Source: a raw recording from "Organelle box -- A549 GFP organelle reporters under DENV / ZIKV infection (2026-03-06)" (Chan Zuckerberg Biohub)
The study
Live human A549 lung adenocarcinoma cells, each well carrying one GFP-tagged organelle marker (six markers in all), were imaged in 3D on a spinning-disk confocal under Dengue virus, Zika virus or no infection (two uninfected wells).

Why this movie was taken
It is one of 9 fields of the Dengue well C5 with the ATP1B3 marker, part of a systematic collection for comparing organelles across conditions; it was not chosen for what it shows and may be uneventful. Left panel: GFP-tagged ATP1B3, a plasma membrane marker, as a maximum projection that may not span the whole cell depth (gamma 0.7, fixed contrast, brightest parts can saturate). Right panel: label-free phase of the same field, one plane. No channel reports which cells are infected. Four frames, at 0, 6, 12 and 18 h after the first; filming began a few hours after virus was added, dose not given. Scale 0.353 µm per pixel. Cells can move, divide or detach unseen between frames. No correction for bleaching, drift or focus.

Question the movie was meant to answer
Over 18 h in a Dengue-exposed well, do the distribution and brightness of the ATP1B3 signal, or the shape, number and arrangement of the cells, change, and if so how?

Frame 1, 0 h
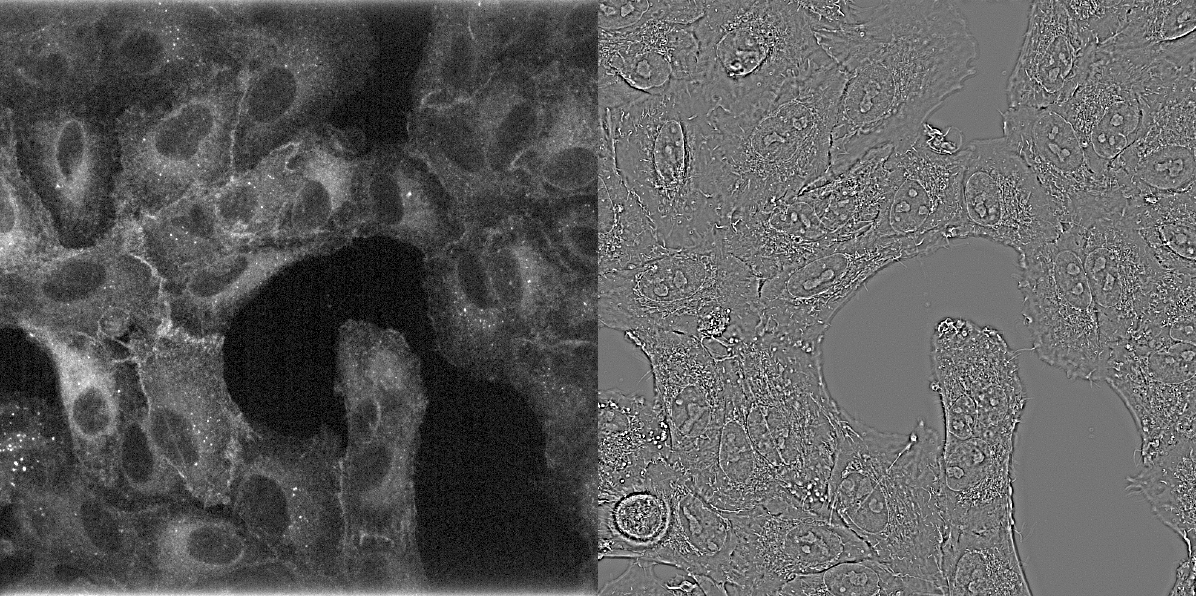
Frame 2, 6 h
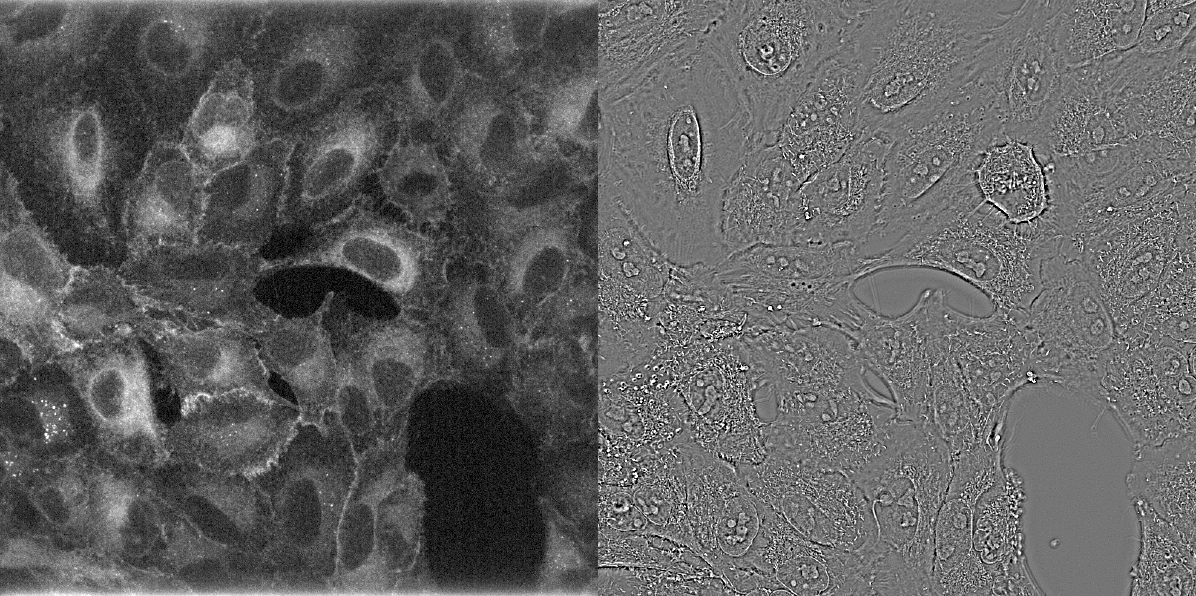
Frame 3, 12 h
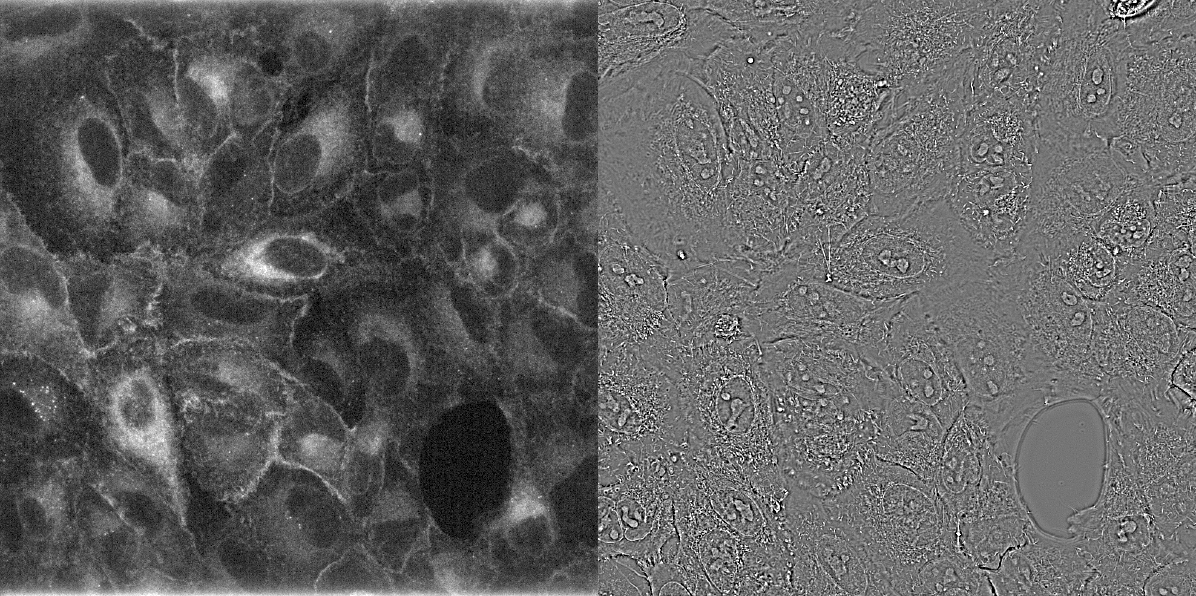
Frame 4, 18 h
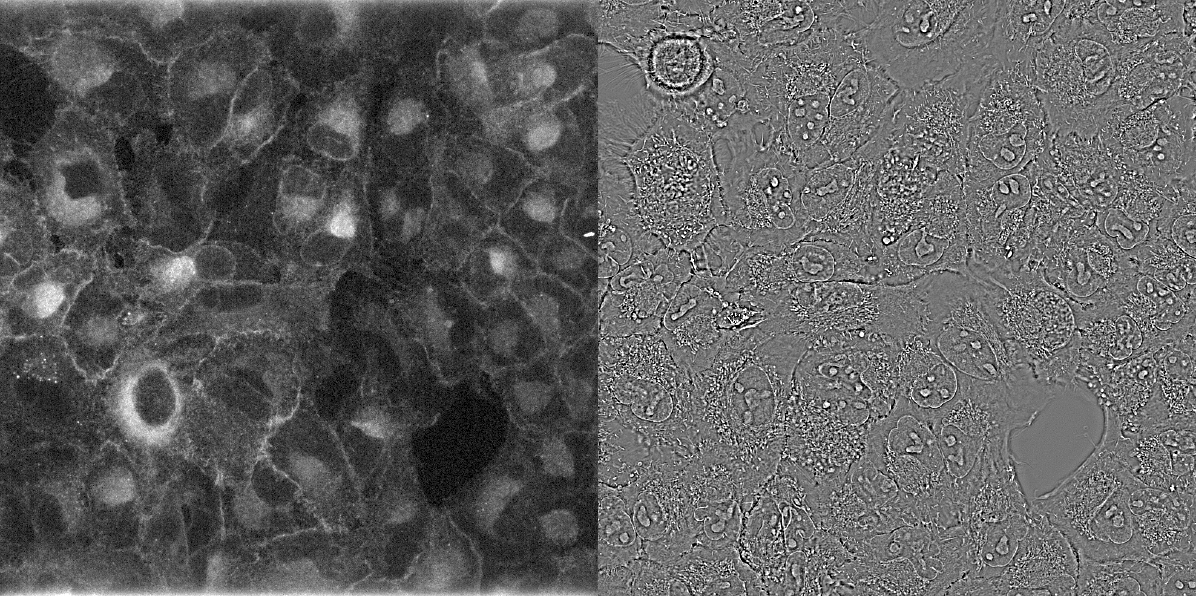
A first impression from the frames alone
ATP1B3 gathers into one compact juxtanuclear patch per cell, often against a notched nucleus, without a rise in overall label. Frames: distinct patches rise from about 4-5 at 0 and 6 h to 14 at 12 h and 18 at 18 h, while contacts keep their label and cytoplasmic haze does not brighten. Several nuclei are flattened or indented where they meet the patch. Earlier comparison found similar patches in a second Dengue field and a Zika field, and fewer or weaker ones in uninfected fields. Knowledge: flaviviruses rebuild ER into replication compartments, and β subunits are assembled in the ER. Inference: a plasma-membrane pump subunit may be held in, or drawn with, ER that the virus has rearranged. Alternatives are a compacted Golgi, crowding-related rounding of cells, and thicker cytoplasm.

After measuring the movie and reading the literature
Membrane pump marker gathers beside nuclei after virus
In one Dengue-exposed field, the inner part of a glowing membrane-pump protein gathered over 18 hours into a single smooth mass beside about 21 of 49 nuclei, as in a second Dengue and a Zika field (24 of 55) but rarely in three unexposed fields (8 of 93), most simply because the virus rearranges the cell's endoplasmic reticulum, though nothing here labels that organelle or shows which cells are infected.

What cannot be tested comes first: no channel marks infected cells, ER or Golgi, and there is one well per virus. The cause below is inference; the redistribution is not.

ATP1B3 is a β subunit of the sodium pump. Its GFP tag marks cell contacts, but much of it is a haze inside the cell that can outline the nuclear envelope, as expected of a protein with a pool in the endoplasmic reticulum, where β subunits are folded.

In the Dengue movie, compact masses beside nuclei go from 3 to 7, 12 and 17 over 0, 6, 12 and 18 h, a fivefold rise per cell area. Mean and median label do not rise and contact lines keep their contrast: the protein is rearranged, not increased. In shuffled tiles at 18 h I counted masses at 45 of 104 nuclei in three virus fields (main 21 of 49, DENV_0 12 of 24, ZIKV_3 12 of 31) and 8 of 93 in three uninfected fields. The count was only partly blind. Masses pasted into uninfected frames were found 18-20 times in 20, so their scarcity there is not blindness of the detector to strong masses.

The projection could lend false brightness to thick cell centres. Removing the part explained by phase texture left 16 of 17 masses, and blurring reduced rather than created them. Texture in one plane is a weak thickness proxy, and at 12 h and in the Zika field the masses are also texture-rich, so thickness is made less likely, not excluded. Six-hourly frames hide how each mass forms.

Evidence against: under looser thresholds one uninfected field gains broad perinuclear haze to levels equal to some virus fields; the Zika count stops rising at 12 h; the cytoplasm around masses is not measurably dimmer, though ER withdrawal would predict it. Notched nuclei were seen by eye only.

The best reading is a known one. PMC10754076 shows Zika and Dengue gathering ER into perinuclear compartments of 50-300 µm², rising from 16 h after infection; the main-field masses have a median half-maximum area of 84 µm². PMC9640912 reports rising perinuclear ER signal in live Dengue-infected cells. The pump subunit need only be carried along. That the virus holds the pump back is not shown, although ER retention of β subunits occurs under high CO2 (PMC7073107). A compacted Golgi remains possible.

No source paper was found, nor a report of ATP1B3 position in these infections. What is left as new is small: a plasma-membrane marker may also report virus-linked ER rearrangement. Co-staining for dsRNA, an ER marker and a Golgi marker, in matched uninfected wells, would settle it.

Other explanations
1. Compacted Golgi or recycling compartment (about 14%): single and juxtanuclear. Against: smooth, ball-like, not ribbon-like by eye. Cannot be excluded without a marker; ER plus Golgi is possible.
2. Thicker cytoplasm or rounding (about 6%): regressing out phase granularity leaves 16 of 17 main-field patches at 18 h (DENV_0 5 of 6, ZIKV_3 11 v 10) and 3 in total in the uninfected fields; granularity inside main patches is 1.05x local at 18 h. Against this exclusion: it is 1.32x in main at 12 h and 1.31x in ZIKV_3, the GFP-phase correlation falls in some uninfected fields too, and one phase plane is a poor proxy for thickness.
3. Crowding (about 4%): gap holds in each tile bin, but the densest virus bin is all main field and the densest uninfected bin is 2 tiles. U2_5 at 0.89 cover has 1 patch, DENV_0 at 0.68 cover has 6.
4. Well, passage or general stress/interferon difference (about 6%): 2 v 2 wells cannot exclude it; the rise within the well argues against a fixed difference.
5. Focus, bleaching, display, saturation: unlikely; see blur test, fixed contrast and <0.03% saturation.

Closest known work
Nearest, PMC10754076 (opened at passages): Zika and Dengue concentrate ER in perinuclear main replication compartments, 50-300 µm², rising from 16 hpi; captions of Fig. 1E-L and 2A and text on Fig. S2 suggest they show this. Same: single compact juxtanuclear mass, both viruses, hours-scale growth. Differs: dedicated ER reporter, HeLa in the live series, viral proteins and dsRNA stained. Left as new: only that a tagged pump subunit used as a plasma-membrane marker shows a similar mass, in A549.
PMC9640912 (opened at passages): live reporter; perinuclear ER intensity rises in Dengue-infected cells. Differs in marker; theirs is an intensity rise.
PMC7073107 (opened at passages): high CO2 retains Na,K-ATPase β in the ER of alveolar cells; no virus.
PMC7363852 (opened at passages): ouabain blocks Zika replication; no subunit relocalisation in passages read.
PMC7708840, PMC11915877 (not opened, abstracts): Zika dense central ER; JEV NS1 concentrates ER.
No paper found on ATP1B3 position in Dengue or Zika infection.

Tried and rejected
Looser blob thresholds: broad haze in U1_4 is then counted. Global CV and 99/50 ratio: poor discriminators, single bright cells dominate. Peripheral dimming (percentile ratio, and ring around patches): both negative, so the 'darker cytoplasm around' impression was dropped. Phase granularity as thickness proxy: used, weak. Nuclear indentation was not measured. Tracking of single cells not attempted at 6 h spacing. DENV_2 refused at the limit.

